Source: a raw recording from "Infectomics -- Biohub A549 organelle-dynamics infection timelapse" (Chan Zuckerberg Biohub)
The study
Live A549 human lung adenocarcinoma cells carrying a fluorescent organelle reporter were imaged in 3D over time on Mantis, a correlative label-free and light-sheet microscope, to record organelle dynamics with and without viral infection. With this marker the archive lists 8 uninfected control fields (wells B1, B3) and 8 fields given dengue virus at MOI 5 (wells B2, C2).

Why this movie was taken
It is one uninfected control field, well B1, with no virus or vehicle added, for comparison with the dengue wells. Top: fluorescence, green = TOMM20 (mitochondria). A viral sensor (magenta) is listed, but this well shows only background there, so its cells appear to lack it. Bottom: label-free phase of the same field, one plane. 125 frames, 10 min apart, from 4 h to 24.67 h after the other wells were infected (taking the archive's 'hours post perturbation' as the first frame); 0.185 µm per pixel. Fluorescence is a projection that may not span the whole cell depth, shown with gamma 0.7 and fixed contrast; the brightest parts can saturate. Bleaching, drift and focus were not corrected. Fields of one well may overlap. The field was not chosen for what it shows and may be uneventful.

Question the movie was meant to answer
How do the mitochondria and the cells look and behave over about 21 h without virus, as a baseline for the infected wells?

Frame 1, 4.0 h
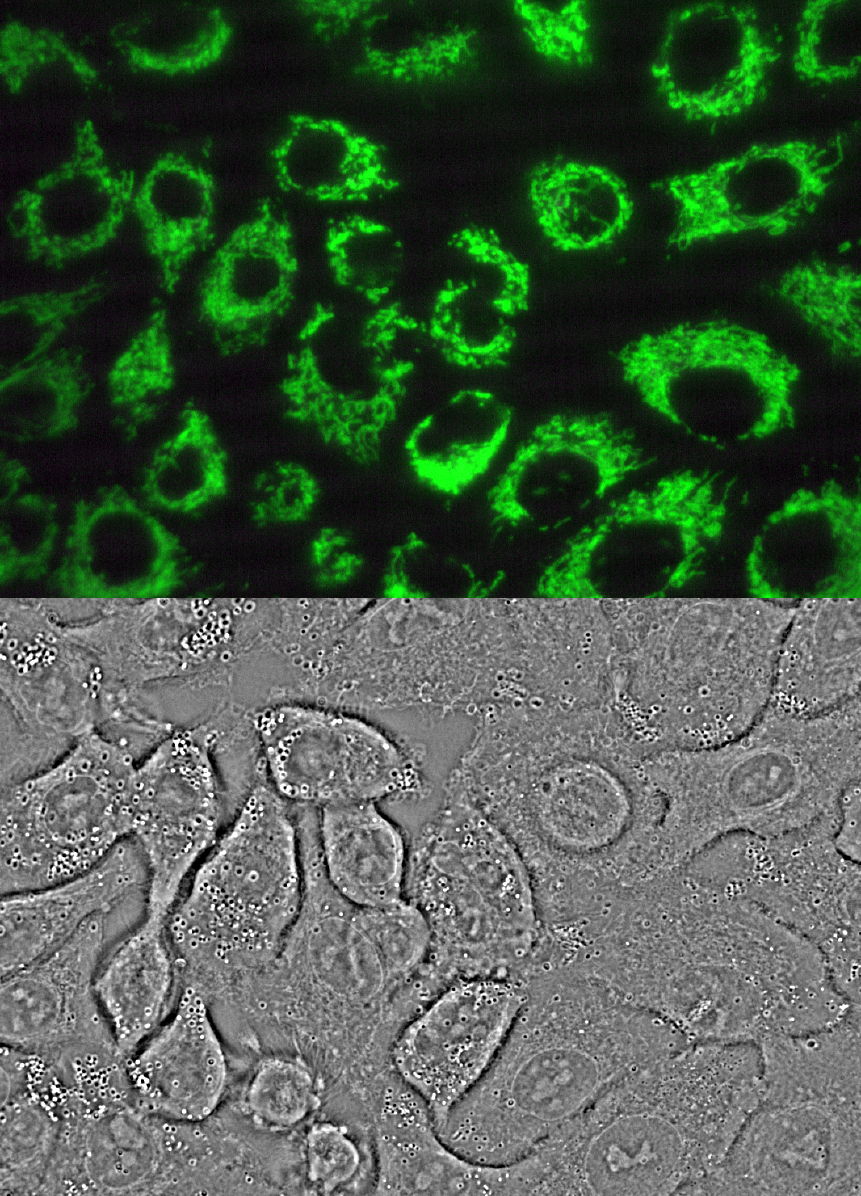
These A549 cells, derived from human lung adenocarcinoma, are growing as a nearly closed, uninfected sheet, and the movie asks how their mitochondria and growth behave without dengue virus. TOMM20 is a receptor of the TOM complex on the mitochondrial outer membrane, so the reporter outlines mitochondria and shows their shape and placement, but not their membrane potential or respiration. In other mammalian cells, microtubule motors spread mitochondria outward from the cell centre, while fusion and fission set their length.

At the start most cells look healthy. Their mitochondria form a dense network around a dark nucleus, often heavier on one side, and thin tubules reach toward the periphery in the broad, flat cells. One round-nucleus cell carries filaments across the nuclear area, probably over or under it. A compact cell packs its mitochondria into an intense crescent, though that signal may be saturated; reporter level and cell thickness could both contribute. The phase image shows nuclei with prominent nucleoli and refractile granules, probably lipid droplets or lamellar-body-like vesicles, abundant in some cells and sparse in others. Two small, rounded neighbours with fine fibres at their edges may be daughters of a recent division, but poorly attached or dying cells could look similar. Bare gaps still leave room for spreading.

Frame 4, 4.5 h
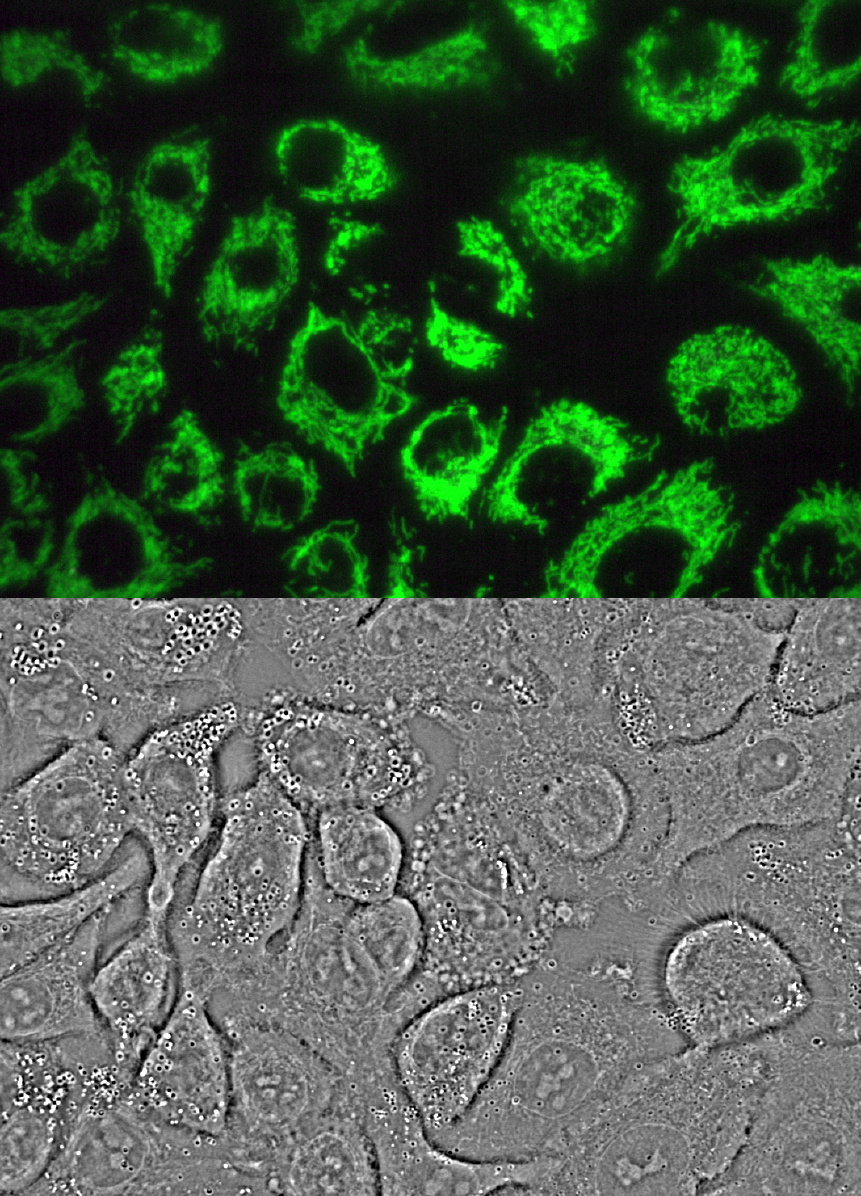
One broad, flat cell abruptly rounds up in the last 10 minutes, probably to enter mitosis. Its mitochondria go from a wide perinuclear crescent to a compact, still filamentous network inside a steep-edged body, and fine fibres radiate from it over the area it vacated. In other adherent cells, mitotic rounding combines loss of focal adhesions with cortical actomyosin tension and leaves such retraction fibres anchored to the substrate. No chromosomes or spindle are clear yet, so detachment from stress remains possible.

The two small rounded neighbours do the reverse, flattening mostly within the first 20 minutes. Nuclei with nucleoli are now visible in them, and their mitochondria extend as tubules around these nuclei, which supports the reading of recent daughters and argues against dying cells.

Near the sheet's centre, a granular cell, or a close pair, flattens and gains a beaded margin of blebs or vesicles while its mitochondria gather into two separate masses. This could be active spreading or early injury.

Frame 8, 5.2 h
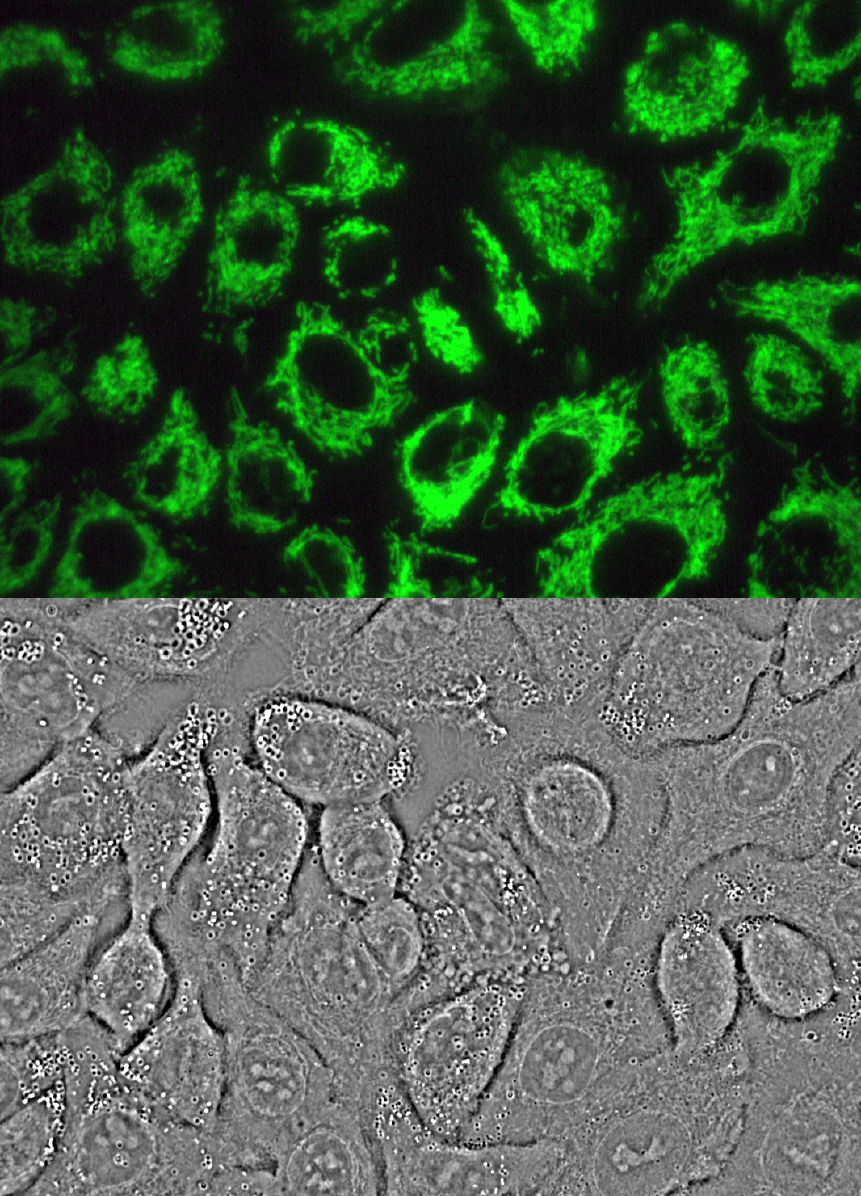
The rounded cell completes division, settling the earlier doubt: it was entering mitosis, not detaching under stress. It becomes nearly spherical by 4.7 h, with retraction fibres around it, and has split into two daughters by 5.0 h, so the sequence from rounding to cleavage takes only about half an hour. Chromosome movements are not resolved here.

While round, the cell holds its mitochondria as many short pieces scattered through the cytoplasm. In other mammalian cells, CDK1-driven Drp1 activity promotes mitotic fission, and such dispersal helps both daughters inherit mitochondria. Here the two daughters receive visibly similar shares. By 5.2 h they are elongating, with short tubules surrounding darker central areas that are probably re-forming nuclei; renewed fusion is plausible but not shown.

The central granular cell, or pair, stays attached, its mitochondria drawn into two dense masses flanking the nuclear region. It has not disintegrated, which weakens but does not exclude injury. A granular neighbour above it loses its beaded margin and becomes a smooth oval, probably through edge retraction.

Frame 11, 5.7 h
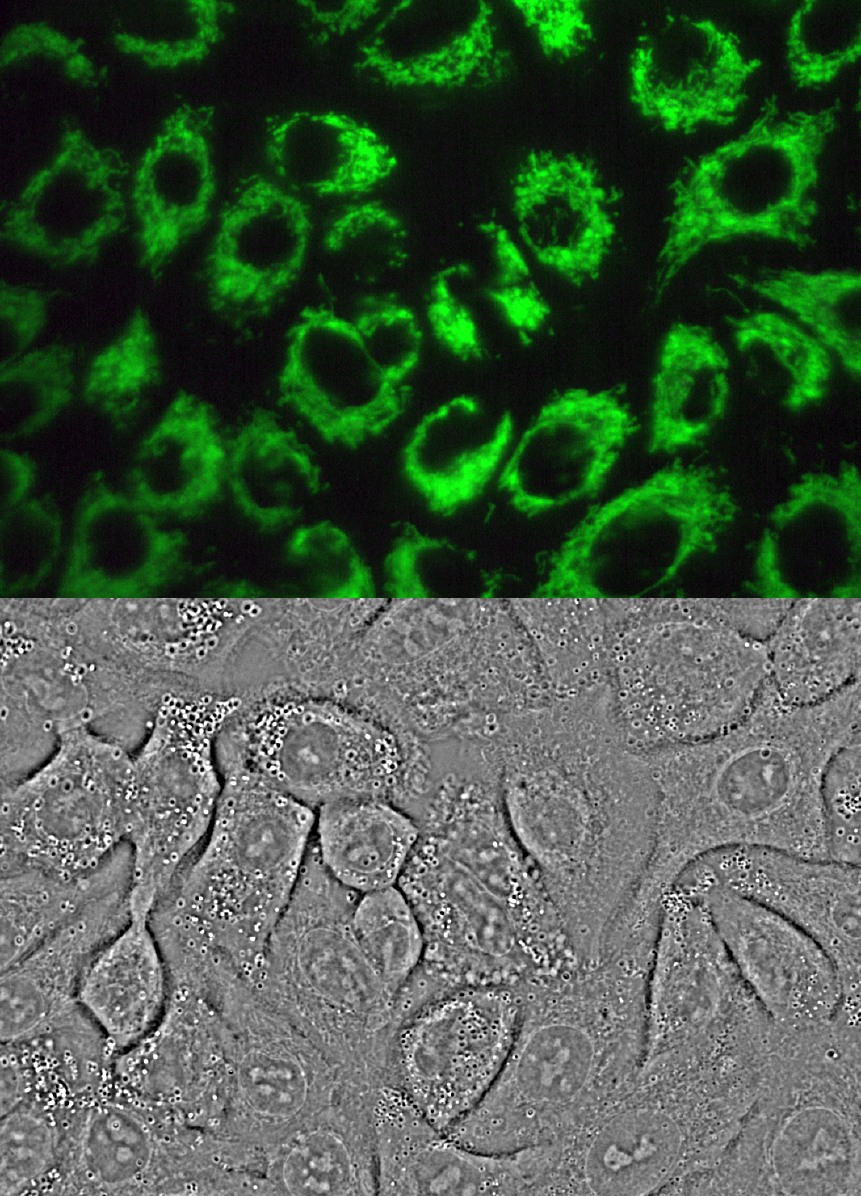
The two new daughters are respreading and rebuilding interphase shape. Both lose their rounded outlines within about 20 minutes: one becomes a broad wedge, the other a tapered spindle, as in other adherent cells, where actin-driven protrusion and new adhesions follow cytokinesis. Their mitochondria shift from near-rings to asymmetric crescents around dark nuclear regions, probably along recovering microtubules. A different small pair, two compact cells joined end to end just left of the central granular cell, also changes shape, and the upper one's mitochondria collect as a cap on one side of its nucleus.

The granular oval cell above them sends out a thin, ruffled margin again, so its earlier rounding was reversible. The central granular cell stays attached, and one of its two mitochondrial masses narrows into linked lobes; injury remains possible, but there is no collapse.

In two large cells, filaments crossing the nucleus thin out, perhaps as they flatten. Tubules blur across many cells at 5.7 h, probably through focus, so this is not evidence of fusion or swelling.

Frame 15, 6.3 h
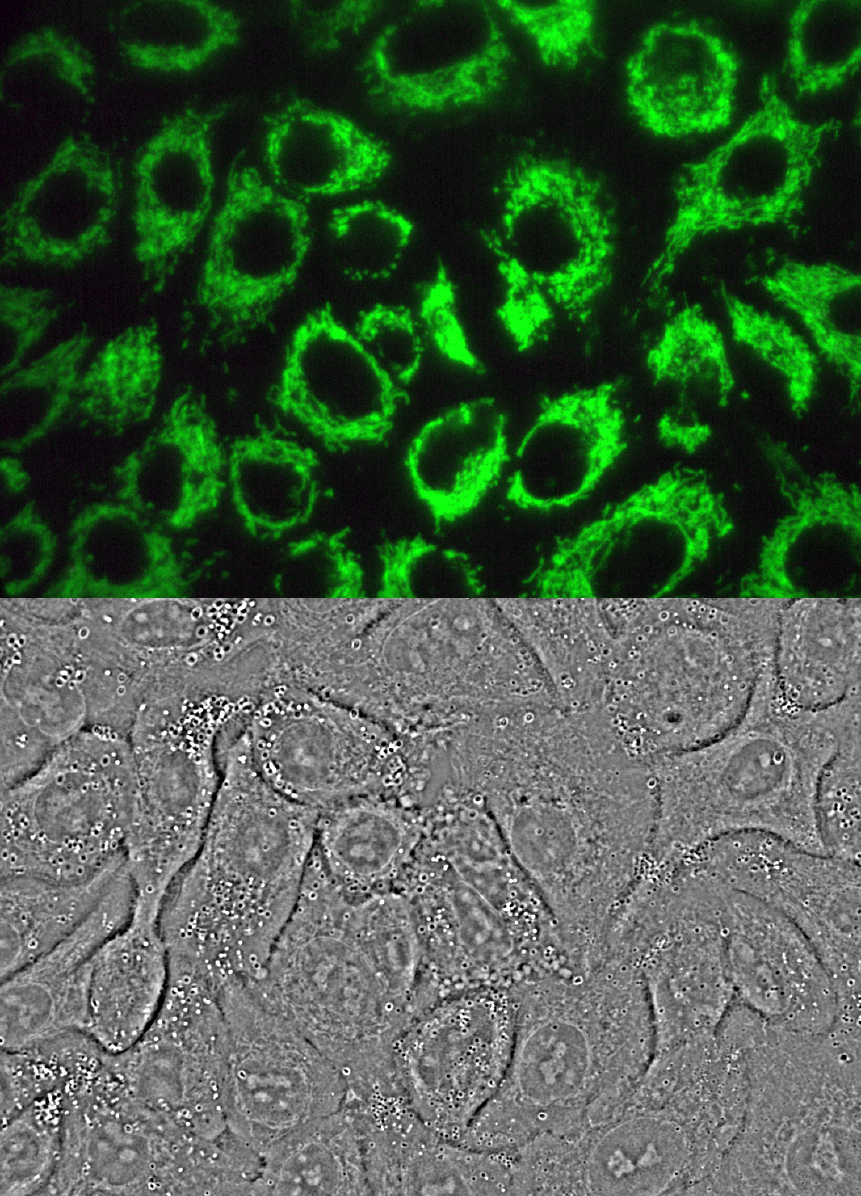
The two new daughters finish most of their respreading. Their thick, phase-dark borders fade as they flatten into the sheet, probably as actin protrusions form new adhesions. In the wedge-shaped daughter, mitochondria rearrange quickly. The ring thins along the sides of the nucleus by 6.0 h, and by 6.2 h it has become a large cap and a small separate cluster on opposite sides. Flattening of the nucleus and microtubule transport could both clear the flanks, although mitochondria outside the projected depth may be missed. This is not another division: no new rounding or furrow appears.

The small pair left of the central granular cell also flattens, especially the lower cell. The upper cell's mitochondria extend from a cap into a broken arc of short pieces around a clear nucleus. The central granular cell keeps its two mitochondrial masses and stays attached, which weakens the case for progressive injury.

In the upper-right cell, the network becomes a compact round ring, perhaps an early step toward mitosis, but the cell remains flat. Sharp tubules return across the field by 5.8 h, supporting defocus as the cause of the earlier blur.

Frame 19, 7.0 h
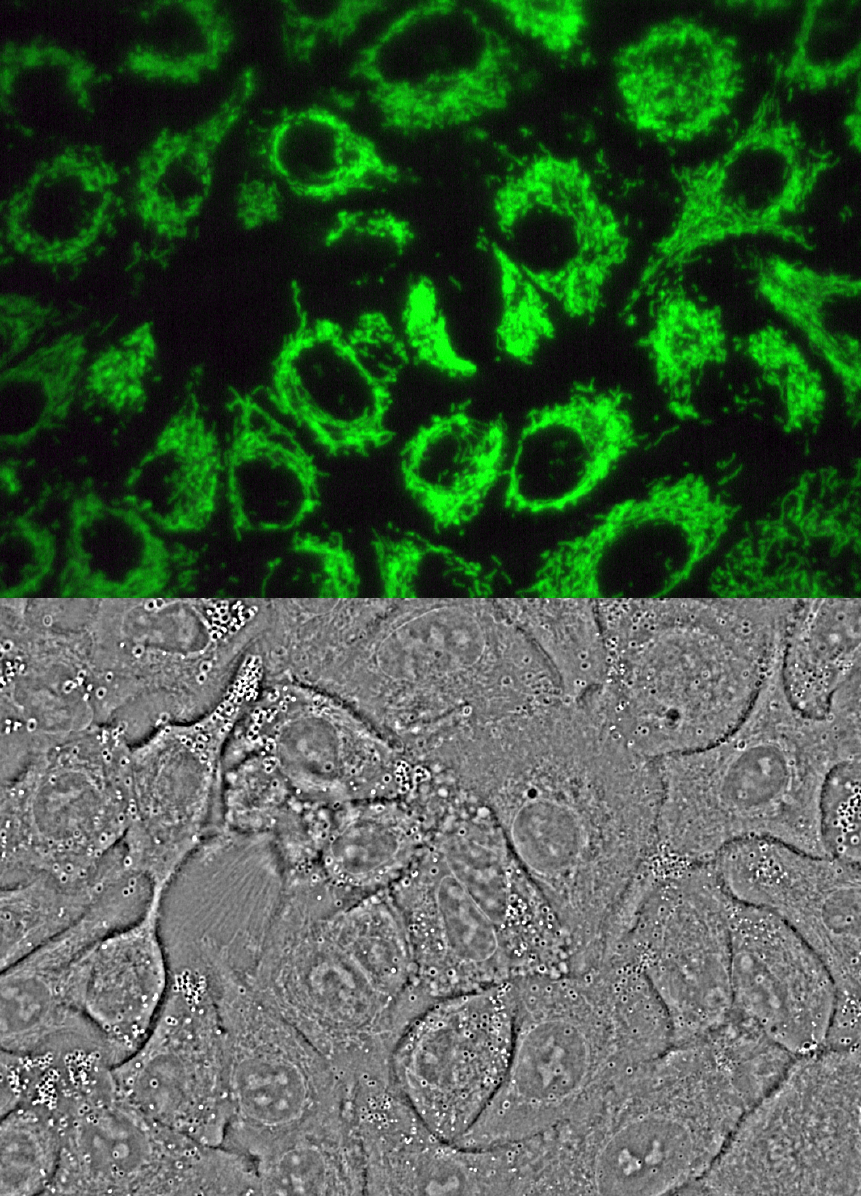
A broad granular cell left of the small central pair pulls in and loses most of its spread area within about 40 minutes. It narrows at 6.5 h, becomes a smooth oval by 6.7 h and shrinks toward its upper neighbours by 6.8 h, leaving a bare patch crossed by fine parallel lines, probably retraction fibres. By 7.0 h its smooth outline has broken into several blebbing lobes beside those neighbours, as at cytokinesis, while its perinuclear mitochondrial ring has dimmed to a small patch. Mitotic rounding could lift most mitochondria out of the imaged depth; detachment or death could look similar, because interphase cells that lose adhesion also leave retraction fibres [PMC10165398], and two daughters are not yet distinct.

The wedge-shaped daughter rejoins its two mitochondrial groups: tubules bridge both flanks of the nucleus at 6.7 h, then converge into one mass with a tail. This is probably microtubule transport, and it shows that the earlier separation was temporary.

The upper-right cell's mitochondrial ring fills into a disc across the nuclear area, but the cell remains flat, so mitotic entry is unproven. The central granular cell or pair stays attached.

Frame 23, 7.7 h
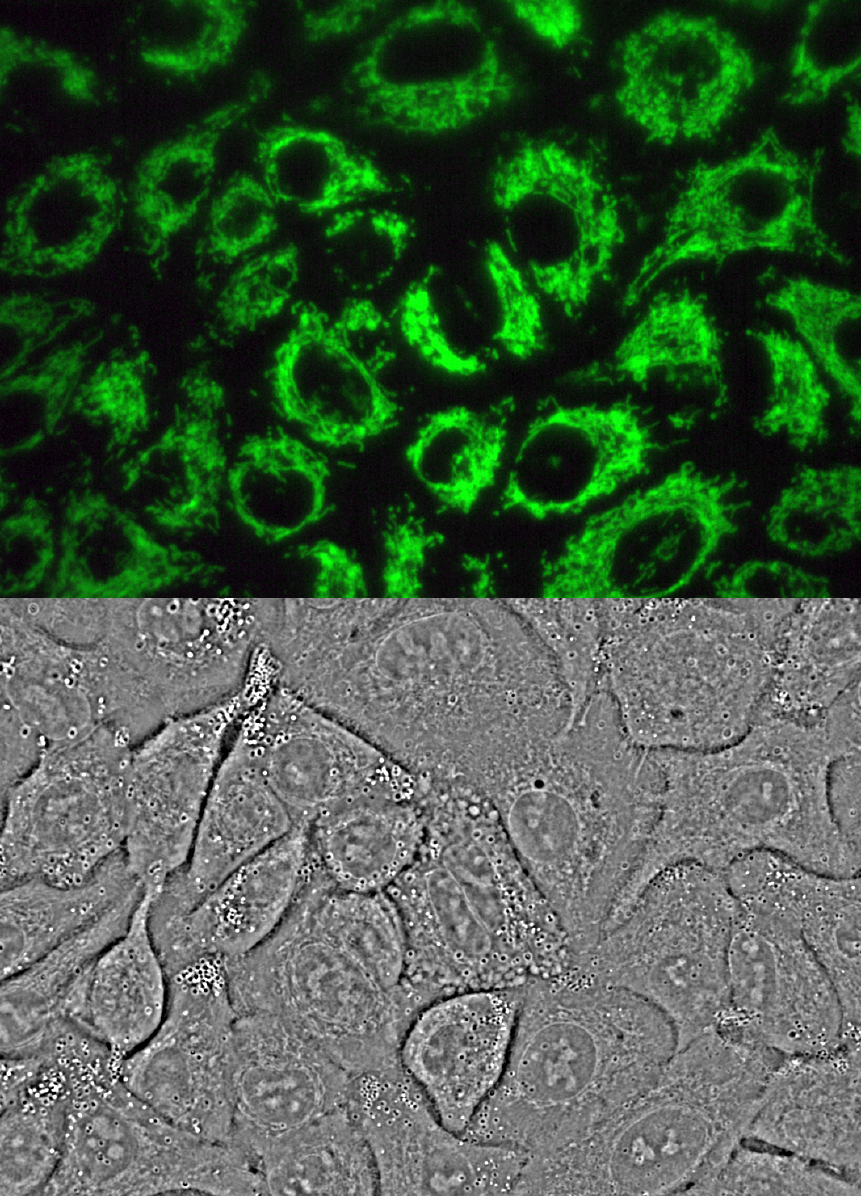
The broad granular cell that retracted was dividing, which settles the earlier doubt about detachment or death. Two compact daughters stand at the edge of its vacated patch at 7.2 h, then stretch back across the bare area by 7.7 h. Their mitochondria, mostly missing from view at 7.0 h, return as two small rings around nuclei, so the rounded cell had probably carried them out of the imaged depth. The retraction fibres probably guided this respreading.

A second, flatter cell in the lower-right corner also divides. It shows a rosette of condensed chromosomes at 7.2 h, consistent with prometaphase or metaphase seen end-on, and two separate daughters by 7.5 h. Its dispersed mitochondria gather and split between them, and rings form around the nuclear regions by 7.7 h.

The upper-right cell's mitochondrial disc opens again toward a ring while it stays flat. That leaves mitotic entry undecided, because a cell here can go from flat to rounded within ten minutes. The compact cell below the central granular pair draws in its edges, but its nucleus remains visible, so its fate is open.

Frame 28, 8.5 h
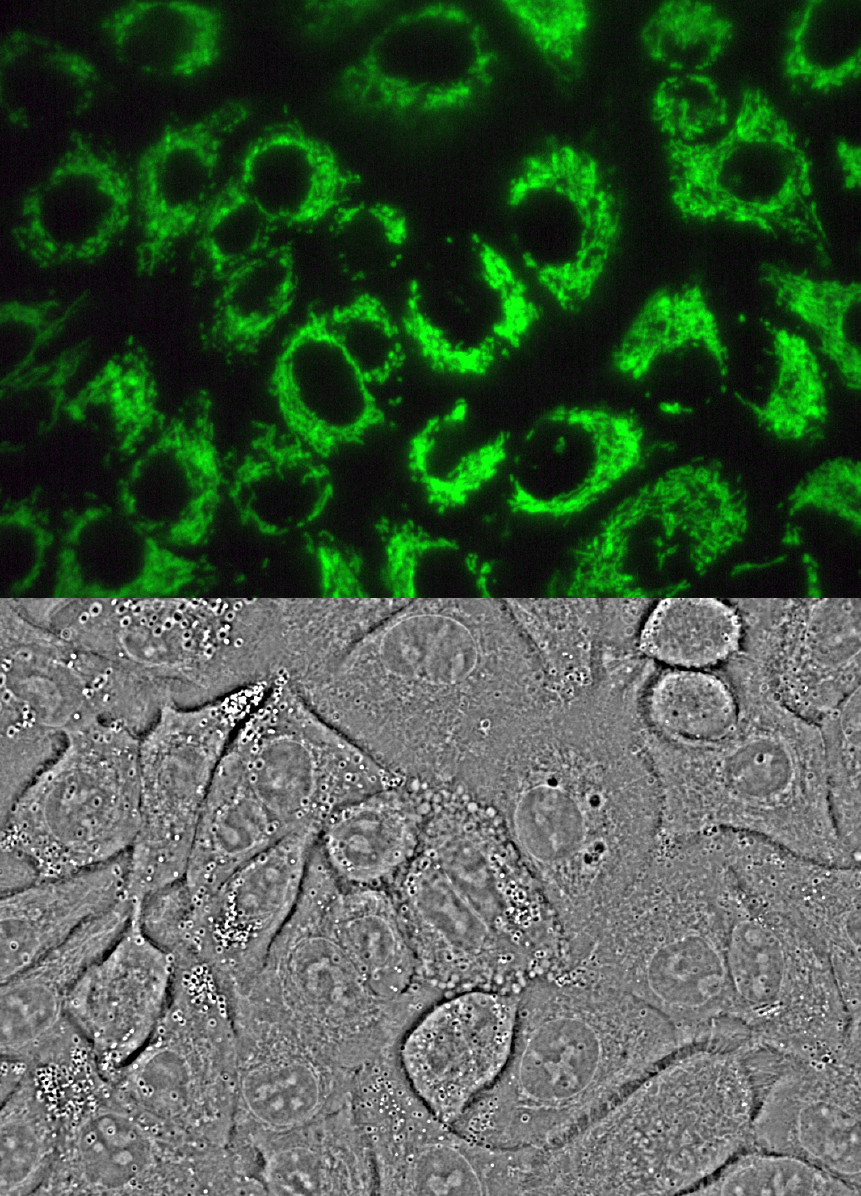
The upper-right cell divides, so its earlier compact ring and disc may have been a prelude to mitosis. Its mitochondria break into short pieces by 7.8 h while it is still spread, it is spherical at 8.0 h, and two daughters are present by 8.3 h. Both are still rounded at 8.5 h, with scattered short mitochondria in each.

The large lower-right cell may follow. Between 8.3 and 8.5 h its upper margin pulls in, leaving fine, probably retraction, fibres; its nuclear outline and nucleoli disappear, and its mitochondria look shorter. This suggests early mitosis, but no chromosomes or full rounding are visible.

The neighbour below the new daughters withdraws its long tail, and the mitochondria there retreat toward the cell body, as when rear adhesions release.

The central granular cell's two mitochondrial masses meet in a U from about 8.2 h, perhaps within one binucleate cell, though two overlapping cells remain possible. The compact cell below stays contracted without dividing.

